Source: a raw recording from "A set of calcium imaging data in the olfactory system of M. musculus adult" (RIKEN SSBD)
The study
In vivo two-photon GCaMP imaging at several levels of the adult mouse olfactory system, comparing activity during nasal airflow (natural breathing, artificial sniffing or continuous flow) and during odors at several dilutions.

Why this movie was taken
One of many recordings in a concentration and airflow series. It shows olfactory bulb mitral/tufted cells (dendrites in glomeruli, inferred) with amyl acetate 1:100000 (inferred from the label) under continuous airflow instead of sniff pulses (also inferred); a companion recording uses periodic airflow. The odor itself may be pulsed. GCaMP variant is not recorded. Both panels show the same 509 x 24 µm strip, 0.66 µm per pixel, enlarged 3x. Top: gray fluorescence, fixed contrast, lightly smoothed. Bottom: dF/F against the 41-46 s mean, 4 µm blur: black no change, red +30%, yellow +80%, white +150% or more, blue -25%, cyan -50%. 188 frames, 0.106 s apart, each the mean of 3 scans, cover 41.0-60.8 s of a 315 s recording. Stimulus times are not recorded; the first of six odor presentations is inferred at about 48 s from other sampled trials. No motion, bleaching or detector-offset correction, so drift may mimic change.

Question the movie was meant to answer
Does mitral/tufted signal change around a dilute odor presentation under continuous airflow, and if so where and with what time course?

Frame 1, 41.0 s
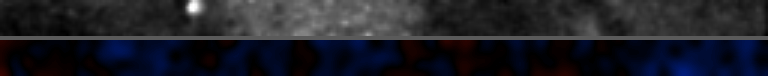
Mitral and tufted cells are the olfactory bulb's output neurons. Each sends an apical dendrite into a glomerulus, where sensory axons carrying one odorant receptor type release glutamate onto it, while periglomerular and short-axon cells restrain both the input and the dendrites. Depolarization and spiking let calcium into the dendritic tuft, and GCaMP reports that calcium with a lag of tenths of a second or more. In other work, sensory neurons also respond to the mechanical force of airflow, so pulsed sniffing gives the bulb a rhythm of its own. Steady flow, inferred here, should remove that rhythm and test what dilute amyl acetate can drive alone.

The strip probably crosses several glomeruli. One grainy, brighter domain about 125 µm wide has the size of a single glomerulus, its texture fitting packed dendritic branches. The compact bright body beside it, roughly 10 µm across, could be a juxtaglomerular or tufted cell soma, although brightness alone does not mean it is active. The network appears to be at rest: dF/F shows only weak, scattered departures either side of baseline, slightly low toward one end, with no glomerulus-shaped response. Resting brightness reflects indicator amount and dendrite density as well as calcium, so the dimmer neighbours need not be less active.

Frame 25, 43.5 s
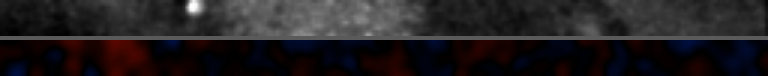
The network is still at baseline, with no sustained response, but its weak fluctuations are organized by glomerulus. The bright domain rises about 5-7% near 41.5 s, falls to about -5% by 41.8 s, and makes two separate dips, to -7% at 42.6 s and -6% at 43.1 s, with a small rise between them. The swings stop at the domain's edges, while the far-end tissue tends to move the other way. That argues against a strip-wide change in brightness.

Dendrites of sister mitral and tufted cells share input within a glomerulus, and in other work gap junctions and glutamate spillover synchronize them, with external tufted cells bursting spontaneously (PMC5776129). Shared background activity of this kind is probably most of the flicker. Airflow contributes little rhythm here: in the companion recording of the same strip, this glomerulus follows every artificial sniff, swinging about +20% to -35% every 0.6 s, whereas here almost nothing is left at that period. It is therefore strongly airflow-driven, and steady flow has removed its sniff rhythm. The bright putative soma shows no clear change. A real odor response should exceed this flicker.

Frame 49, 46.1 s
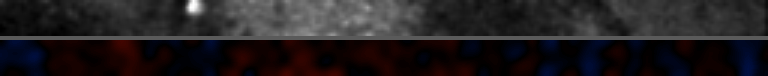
The mitral/tufted network is still without an odor-like response, but the dendrites of the bright glomerulus keep dipping together, briefly. GCaMP in this domain is slightly above its mean at 44.0 s, falls to about -5% at 44.8 s, recovers to +5% at 45.0 s, and falls again to -8% at 45.3 s before returning to slightly positive at 46.1 s. Each dip lasts only a few tenths of a second, so it probably reflects a momentary lull in shared spontaneous drive, with calcium being cleared from the tufts. Periglomerular inhibition could contribute, but this signal cannot separate it from reduced excitation.

The far-end tissue rises as one to about 5-7% from 44.5 to 44.8 s, up to an oblique edge. This looks like a weak spontaneous activation of sister dendrites there. It is then low together with the bright domain at 45.2-45.3 s, so the opposition noted earlier is not consistent. These swings, all under 10%, set the background against which a dilute-odor response must be judged.

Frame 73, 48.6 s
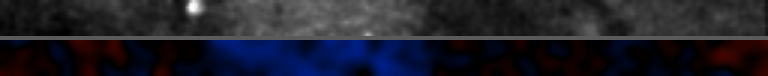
The dendrites of the bright glomerulus keep losing and regaining calcium together, and end this interval in another brief dip. They are at about -5% at 46.6 s, reach -8% at 47.0 s, are slightly positive at 47.4 s and mixed near baseline at 47.8-48.2 s, then fall to -8% across nearly the whole domain at 48.6 s. The fall stops at the glomerular borders while neighbouring tissue stays near baseline, so a strip-wide brightness change is unlikely. A focus shift is not excluded.

A fall implies that these tufts held some tonic calcium at rest. In other work, part of such resting activity comes from sensory neurons firing on their own or in response to airflow (PMC13116878). The timing, shortly after the inferred odor onset, invites an explanation by odor-driven suppression through periglomerular and short-axon cells. However, this dip is no deeper than those at 45.3 and 47.0 s, so another spontaneous lull is the simpler reading. No glomerulus shows excitation yet.

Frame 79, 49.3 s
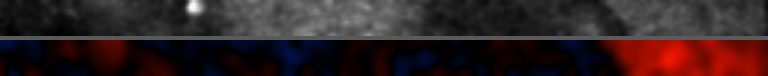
Mitral and tufted dendrites in the far-end tissue are abruptly activated, the first excitation large enough to stand out from the background. Their GCaMP signal, slightly low or mixed from 48.7 to 49.2 s, jumps to about 18% above baseline within one 0.1 s frame at 49.3 s, several times its resting flicker. The rise fills the visible tissue up to a sharp oblique edge that also shows in resting fluorescence, so this is probably one glomerulus cut off by the field's end, its sister dendrites driven together by shared receptor input. Nearby tissue stays near baseline, which argues against a strip-wide artifact.

The timing fits the inferred odor onset, with airflow delivery, receptor transduction and indicator lag accounting for about a second's delay. A synchronized spontaneous burst remains possible until the signal grows or lasts.

The bright glomerulus recovers by 48.8 s, dips to about -5% at 49.1-49.2 s and returns to baseline at 49.3 s, so it shows ongoing fluctuation rather than a lasting suppression.

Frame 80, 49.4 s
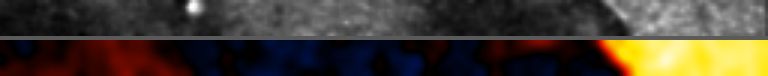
The mitral and tufted dendrites of the far-end glomerulus are now strongly and synchronously excited: GCaMP climbs from about 18% to roughly 100% above baseline in a single 0.1 s frame. The whole visible tuft brightens in fluorescence too, and the rise still ends at the same oblique border. That confinement fits sister dendrites sharing one receptor's input. So steep a rise suggests that convergent sensory glutamate is being amplified, probably by dendritic spikes, calcium-channel opening and external tufted cell bursting, with GCaMP's nonlinearity steepening it further.

The size, more than ten times the earlier flicker, favours an odor response over a spontaneous burst, though how long it lasts is still unknown. If it is odor-driven, dilute amyl acetate can recruit this glomerulus without sniff pulses.

A second patch of tissue, near the opposite end, has begun to rise as well. Its 8% is about four times its own resting flicker, so other dendrites are probably being recruited. The bright glomerulus stays slightly below its mean, too weakly to claim lateral inhibition.

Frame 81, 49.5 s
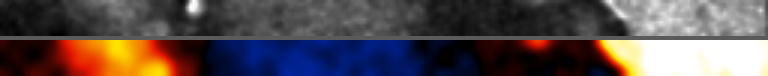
Mitral and tufted dendrites in a second glomerulus, near the opposite end of the strip, have now joined the response. Their GCaMP signal climbs from about 8% to 50% above baseline in one frame, across a patch some 60 µm wide that also brightens in raw fluorescence. Its onset came about 0.1 s behind the far-end glomerulus. Two separated glomeruli rising almost together favour a common odor drive. In the companion recording with periodic airflow, the same two glomeruli respond near the same inferred odor time, in the same order and with the same lag, which makes a chance spontaneous event unlikely. The lag probably reflects weaker or less sensitive receptor input, or slower recruitment of dendritic amplification.

The far-end tuft mostly reaches 150%, the display ceiling, so calcium is still accumulating there and its peak is hidden.

Between them, the bright glomerulus falls almost uniformly to about -11%. Lateral inhibition through short-axon cells, which reach other glomeruli and can inhibit their output neurons (PMC6565375), is a candidate, but the dip is only slightly deeper than those before the odor, so its further course must decide.

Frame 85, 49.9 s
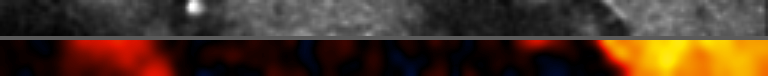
Calcium in both excited glomeruli peaks and is already being cleared, so their mitral and tufted dendrites fired a brief synchronized burst. GCaMP in the second glomerulus peaks at 49.6 s, at about 80% on average, and drops to about 16% by 49.9 s. The far-end tuft is at the display ceiling until 49.6 s, then falls to about 60%. Decay this fast means drive dropped sharply, probably through burst termination and periglomerular feedback inhibition, with pumps removing calcium.

The bright glomerulus does the reverse: its dip reaches about -16% at 49.6 s, twice as deep as any dip before the odor, then recovers to baseline by 49.9 s. Both the depth and the matched timing support odor-timed suppression, probably lateral inhibition, although the odor could also reduce this glomerulus's own sensory input. Coincidence with a spontaneous dip is less likely but possible.

A small structure near the far-end glomerulus, perhaps a soma or dendrite, rises to about 45% at 49.6 s and halves by 49.9 s. It therefore follows the burst, and is probably a process of an output or juxtaglomerular cell driven by the same event.

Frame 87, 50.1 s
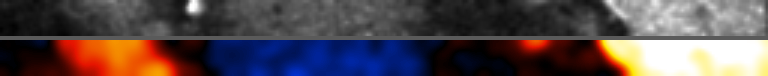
Mitral and tufted dendrites in both responding glomeruli fire a second burst. The far-end tuft reloads with calcium first: GCaMP rises from about 60% at 49.9 s to 110% at 50.0 s, and most of it is at or near the ceiling by 50.1 s. The second glomerulus is still at its trough, about 13%, at 50.0 s, then climbs to about 40%, again roughly 0.1 s behind. The far-end tuft starts before its first burst has cleared, so it builds on leftover calcium.

The bursts begin some 0.6-0.7 s apart, close to the artificial sniff interval used in the companion recording, but no sniff pulses are expected here. Because the airflow-driven bright glomerulus has shown no clear rhythm near that period, a residual nasal airflow rhythm is not well supported. External tufted cell bursting paced by feedback inhibition, or unevenness in odor delivery, may fit better.

The bright glomerulus turns almost uniformly negative again, to about -12%. Its shallow dips at 48.6 and 49.2 s came before any excitation, so part of this fluctuation is independent of the odor, yet neither approached the depth reached at 49.6 s.

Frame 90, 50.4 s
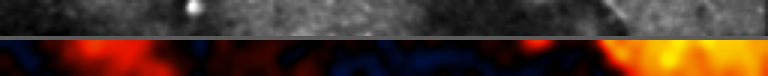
Mitral and tufted dendrites in both responding glomeruli end their second burst and clear calcium again. GCaMP in the second glomerulus peaks at 50.2 s, at about 60%, and falls to about 20% by 50.4 s. The far-end tuft leaves the display ceiling after 50.2 s and drops to about 60%. The second glomerulus peaks lower than in its first burst, and in the companion recording its second burst is lower too, which supports receptor adaptation or presynaptic inhibition of its sensory axons.

The bright glomerulus is lowest at 50.2 s, near -16%, and recovers to baseline by 50.4 s. Both burst-locked dips are twice as deep as any dip before the odor. In the companion, the same glomerulus normally brightens about 17-26% with every sniff, but fails to rise above baseline in the two sniffs during the odor response. Odor-timed suppression is therefore likely. Interneurons driven by the active glomeruli are a probable source, and in other work stronger excitation drives stronger suppression in subsets of mitral/tufted glomeruli (PMC11908152). Reduced sensory input cannot be excluded.

The small structure beside the far-end glomerulus peaks again near 45% and falls to about 30%, so it shares the bursts.

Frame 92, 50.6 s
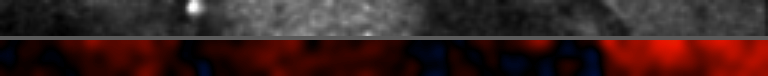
Calcium keeps clearing from the mitral and tufted dendrites of both responding glomeruli, with no third burst yet. The far-end tuft falls from about 60% at 50.4 s to 37% at 50.5 s and 17% at 50.6 s, a time constant near 0.2 s. The second glomerulus drops to about 8% by 50.5 s and then levels off. Both are now well below their trough between bursts, so the signal left at that trough was leftover calcium between closely spaced bursts rather than sustained drive. The smooth, slowing fall suits pumps and exchangers removing calcium after excitation has largely stopped, with indicator unbinding also shaping it.

The bright glomerulus turns weakly positive, about 5%, as the others fall. Its suppression thus ends with the bursts, as expected if interneurons driven by the active glomeruli caused it, and it leaves no lasting depression. If the 0.6-0.7 s interval holds, another burst is due about now; its absence would suggest that odor drive is fading or adapting.

The small structure near the far end falls along with the tuft, to about 13%.

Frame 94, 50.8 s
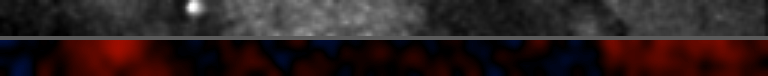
No third burst comes from the far-end glomerulus: its mitral and tufted dendrites keep clearing calcium, with GCaMP falling from about 17% to 11% at 50.7 s and 8% by 50.8 s. Far-end bursts began near 49.3 and 50.0 s, so another was due around 50.6-50.7 s. Its sensory drive has probably dropped below the level that triggers the dendrites' regenerative burst, through odor ending, receptor adaptation or presynaptic inhibition.

The second glomerulus almost reaches baseline at 50.7 s, then recovers from about 4% to 9% at 50.8 s. That is several times its resting flicker, so its dendrites are weakly excited again rather than simply clearing calcium. The timing is close to that of its next expected burst, but the rise is small. Weak lingering odor input is the likeliest source.

The bright glomerulus is only about 2% low at 50.7 s and back at baseline by 50.8 s. With no burst there is no deep dip, which supports burst-linked suppression having deepened the two earlier troughs.

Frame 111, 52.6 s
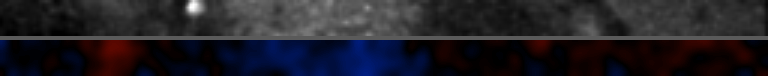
The large odor-like bursts have not returned, but the second glomerulus carries a weak, prolonged tail of activity. Its mitral/tufted dendrites hold about 9-11% above baseline from 50.8 to 51.6 s, then fade to about 3% by 52.6 s. Calcium left from the bursts would have cleared faster, so some drive continued, probably lingering odor or adapted receptor input. The tail is strongest in a core of about 25%, narrower than the burst patch, so only some of the dendrites, or a juxtaglomerular cell, may still be well driven.

The far-end tuft is back at baseline at 51.6-51.8 s, then rises to about 13% at 52.3-52.4 s and is nearly at baseline by 52.6 s. The rise has much the same spatial pattern as the bursts, rim included, and the strip does not shift sideways. A weak later activation is therefore likelier than movement, though a small depth change cannot be excluded.

The bright glomerulus is slightly positive during the far-end rise, then dips to about -6% at 52.6 s with neither responder bursting. Weak excitation does not suppress it, and its small dips also occur on their own.

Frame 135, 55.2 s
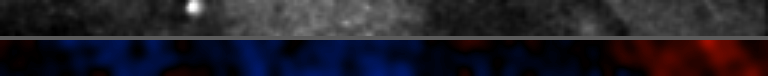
The far-end glomerulus remains intermittently and weakly active, while the second glomerulus drops out of the response. In the far-end tuft, GCaMP is up about 5% at 53.1 s and 9% at 53.9 s, slightly below baseline at 54.3 s, then up about 6-7% at 54.8-55.2 s. These rises only just match or exceed the largest flicker seen before the odor. Their spatial pattern resembles that of the bursts, so mitral/tufted dendrites probably receive weak, fluctuating excitation, from residual odor or spontaneous external tufted bursting, without triggering a regenerative burst. The return to baseline argues against steady drift.

The second glomerulus fades from a weak patch to baseline by 54.3 s and is about 4% low at 55.2 s, so its drive has ended.

The bright glomerulus is mostly slightly low, dipping to about -9% at 53.6 s and recovering to +5% at 54.7 s, just before the far-end rise. Dips of this size match those before the odor and need no inhibition from the responders. The rises are too irregular to define a rhythm.

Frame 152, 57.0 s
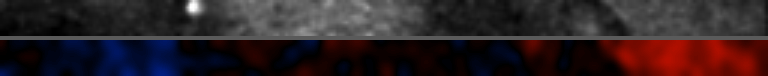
The mitral/tufted dendrites of the far-end glomerulus fall quiet, then are excited again. Their calcium has cleared by 55.5 s, and GCaMP stays within weak flicker of baseline through 56.7 s. By 57.0 s it is about 15% above baseline across nearly the whole tuft, up to the same oblique border, roughly twice the largest flicker before the odor. This resembles the first step of the burst at 49.3 s, so calcium may still be rising. The rise has the same spatial pattern as the odor bursts and the strip does not shift sideways, which points to shared activation of sister dendrites; the sharper border is probably the active rim itself.

A quiet spell of over a second argues against steady residual odor drive. A spontaneous burst, probably led by external tufted cells, is now more likely, though late odor remains possible. The second glomerulus does not join and is about 6% low, unlike in the paired bursts.

The bright glomerulus dips to about -9% at 56.4 s while the far end is quiet, then recovers as it activates, so weak activation there does not suppress it.

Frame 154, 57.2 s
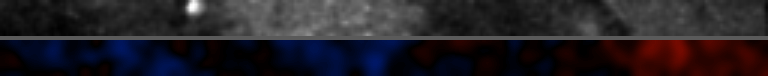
The far-end glomerulus's mitral and tufted dendrites fail to build this activation into a burst, and their calcium is already clearing. GCaMP holds at about 14% at 57.1 s, then falls to about 7% by 57.2 s, with slightly more left in a core nearer the oblique border. The signal at 57.0 s was therefore close to the peak. At 49.3 s a similar first step of about 18% grew more than fivefold within 0.1 s, so the drive here was probably too weak or brief to trigger regenerative amplification, or feedback inhibition cut it short. The fall is about as fast as calcium clearance after the odor bursts, as expected of a small real transient.

The bright glomerulus slips only to about -3%, within its usual fluctuation, so there is no sign that this weak activation inhibits it. The second glomerulus stays slightly low and does not join.

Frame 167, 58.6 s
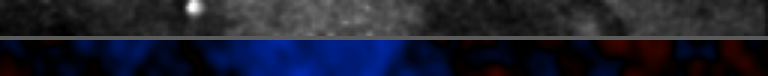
The far-end glomerulus finishes its failed burst and goes quiet. Its mitral/tufted dendrites clear the remaining calcium by 57.4 s, and GCaMP then stays within weak flicker of baseline, slightly low at 58.4 s and patchily positive at 58.6 s. No second step follows, so the activation near 57 s was a brief, weak drive, more like spontaneous network activity than renewed odor excitation. The second glomerulus also stays mixed or slightly low.

The bright glomerulus, mildly low for most of the interval, drops to about -11% across nearly its whole width by 58.6 s, with only small changes outside. This is its deepest dip outside the two odor bursts, though still shallower than the -16% reached there. Neither responder has burst for several seconds, so burst-triggered inhibition is not needed here. A lull in shared tonic drive is the likelier cause, although a brief focus shift could mimic it. Its generally low level may include slow bleaching or drift.

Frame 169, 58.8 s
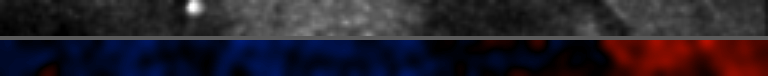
The far-end glomerulus is excited again: its mitral/tufted dendrites go from patchy flicker at 58.6 s to about 8% above baseline at 58.7 s and 11% at 58.8 s, across nearly the whole tuft up to its oblique border. The second step is small, whereas at 49.4 s the signal grew more than fivefold, so the drive has again not triggered regenerative amplification by this point. This is the second such event in about 1.7 s, which suggests recurring weak drive, probably spontaneous external tufted bursting. The rise again has the spatial pattern of the odor bursts and the strip does not shift sideways, so the sharper border is probably the active rim rather than movement, though a depth change cannot be ruled out.

The bright glomerulus recovers from its dip to about -5% as the far end rises. A dip that precedes the excitation cannot be caused by it, so this one reflects the glomerulus's own fluctuating drive. The second glomerulus stays slightly low, unlike in the paired bursts.

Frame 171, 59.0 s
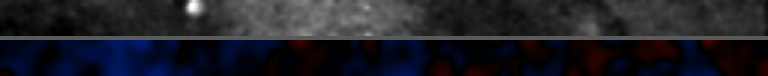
The far-end glomerulus's activation ends as briefly as it began, without becoming a burst. GCaMP in its mitral/tufted dendrites falls from about 11% above baseline to 5% at 58.9 s and is mixed around baseline by 59.0 s. After the odor bursts this tuft cleared calcium with a time constant near 0.2 s, so a fall this fast is what clearance alone should give once a brief, weak excitation stops, within the background flicker. The border and thin process fade with the signal because they belong to the active tuft. Movement out of focus is not needed, though it cannot be fully excluded.

The bright glomerulus is at about -6% at 58.9 s, then returns to near baseline as the far end falls. Its recovery therefore does not track far-end excitation. The second glomerulus stays slightly low, with no sign of renewed odor drive.

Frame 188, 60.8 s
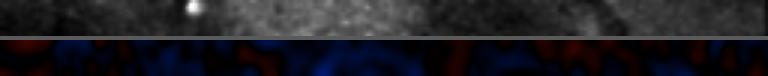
The mitral/tufted network ends this window at rest, with only weak fluctuations left. The far-end glomerulus is slightly low at 59.3-59.6 s and reaches only about 4% at 60.2 s, within its flicker before the odor, so it does not repeat the failed activations near 57 and 58.8 s. The bright glomerulus dips to about -7% at 59.6 s while neither responder is active, an ordinary fluctuation. The second glomerulus sinks to about -8% near 60.0 s and returns to near baseline by 60.8 s. Tissue between the glomeruli does not dim with it, so its low level since about 55 s may reflect reduced tonic drive after the odor as well as slow bleaching or drift.

The two bursts between 49.3 and 50.2 s, shared by two separated glomeruli, were far larger than anything else. The second glomerulus's tail to about 52 s and the weak far-end activations, up to about 15%, also exceeded the earlier background. Dilute odor probably triggered the bursts without sniff pulses: the same glomeruli responded near the same inferred odor time in the companion recording, although stimulus times are still missing.

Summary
Mitral and tufted cells collect odor input through dendritic tufts in glomeruli, where receptor-specific sensory axons excite them and local interneurons restrain them. GCaMP reports the resulting calcium with some lag. From 41.0 to 49.2 s the tufts only flickered, under 10%. At 49.3 s the far-end glomerulus was excited by about 18%, reaching roughly 100% by 49.4 s and the display ceiling by 49.5 s. A second glomerulus, near the opposite end, followed about 0.1 s later and peaked near 80%. Both cleared calcium, then fired a second burst at 50.0-50.2 s, lower in the second glomerulus, at about 60%. The bright glomerulus between them dipped to about -16% during both bursts, twice as deep as any dip before the odor. The far-end tuft then cleared calcium with a time constant near 0.2 s, probably because drive fell or feedback inhibition ended the bursts, while the second glomerulus held a weak tail of about 10% until about 52 s. Afterwards the far-end tuft showed brief rises of up to about 15%, near 52.4, 57.0 and 58.8 s, and the strip ended near baseline at 60.8 s.

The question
Largely answered for this presentation. Mitral/tufted signal clearly changes around the inferred odor time: two separated glomeruli rise from 49.3-49.4 s, burst twice by 50.2 s and mostly clear by 50.8 s, one with a weak tail of about a second more. The frames at 49.4, 49.6, 50.2 and 50.6 s show this best. The bright glomerulus is not excited and is briefly suppressed instead. The response is therefore brief and confined to particular glomeruli. Odor is the likely cause, because the companion recording with periodic airflow shows the same two glomeruli responding about 0.6 s earlier on the clock, in the same order and with the same lag. That recording also shows what steady flow removes: the bright glomerulus follows every 0.6 s sniff there and has almost no signal at that period here. Stimulus times and respiration are missing and only one presentation is covered, so exact latency and trial-to-trial reliability remain open.

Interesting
1. Both responders burst twice, about 0.6-0.7 s apart, despite steady airflow, close to the spacing of the two bursts in the sniff-pulsed companion. The airflow-driven bright glomerulus shows no clear rhythm at that period before the odor, so residual nasal airflow is a weak explanation; external tufted cell bursting with feedback inhibition, or uneven odor delivery, may pace them. The two bursts are clear; their cause is not. Record odor at the nostril and respiration across all six presentations, and test what the bursts lock to.

2. The far-end tuft grew more than fivefold in 0.1 s at 49.4 s, but small first steps near 57.0 and 58.8 s failed. These weak events have the spatial pattern of the bursts and no sideways shift, so they are probably real activity rather than movement. Dendritic amplification may have a threshold that needs strong sensory drive. Confidence is moderate. Grade odor concentration, add a calcium-insensitive fluorophore to control for depth changes, and block glutamate receptors or calcium channels locally.

3. The bright glomerulus dipped twice as deeply during the bursts as at any time before, and in the companion its sniff-driven rises of about 17-26% failed to exceed baseline in the two sniffs of the odor response. Odor-timed suppression of an airflow-driven glomerulus is therefore likely, although shallower dips, to about -11%, also occur alone. Lateral inhibition and reduced sensory input cannot be separated here. Confidence is moderate. Image sensory axons in the same glomerulus, average many odor trials, and block GABA receptors locally.

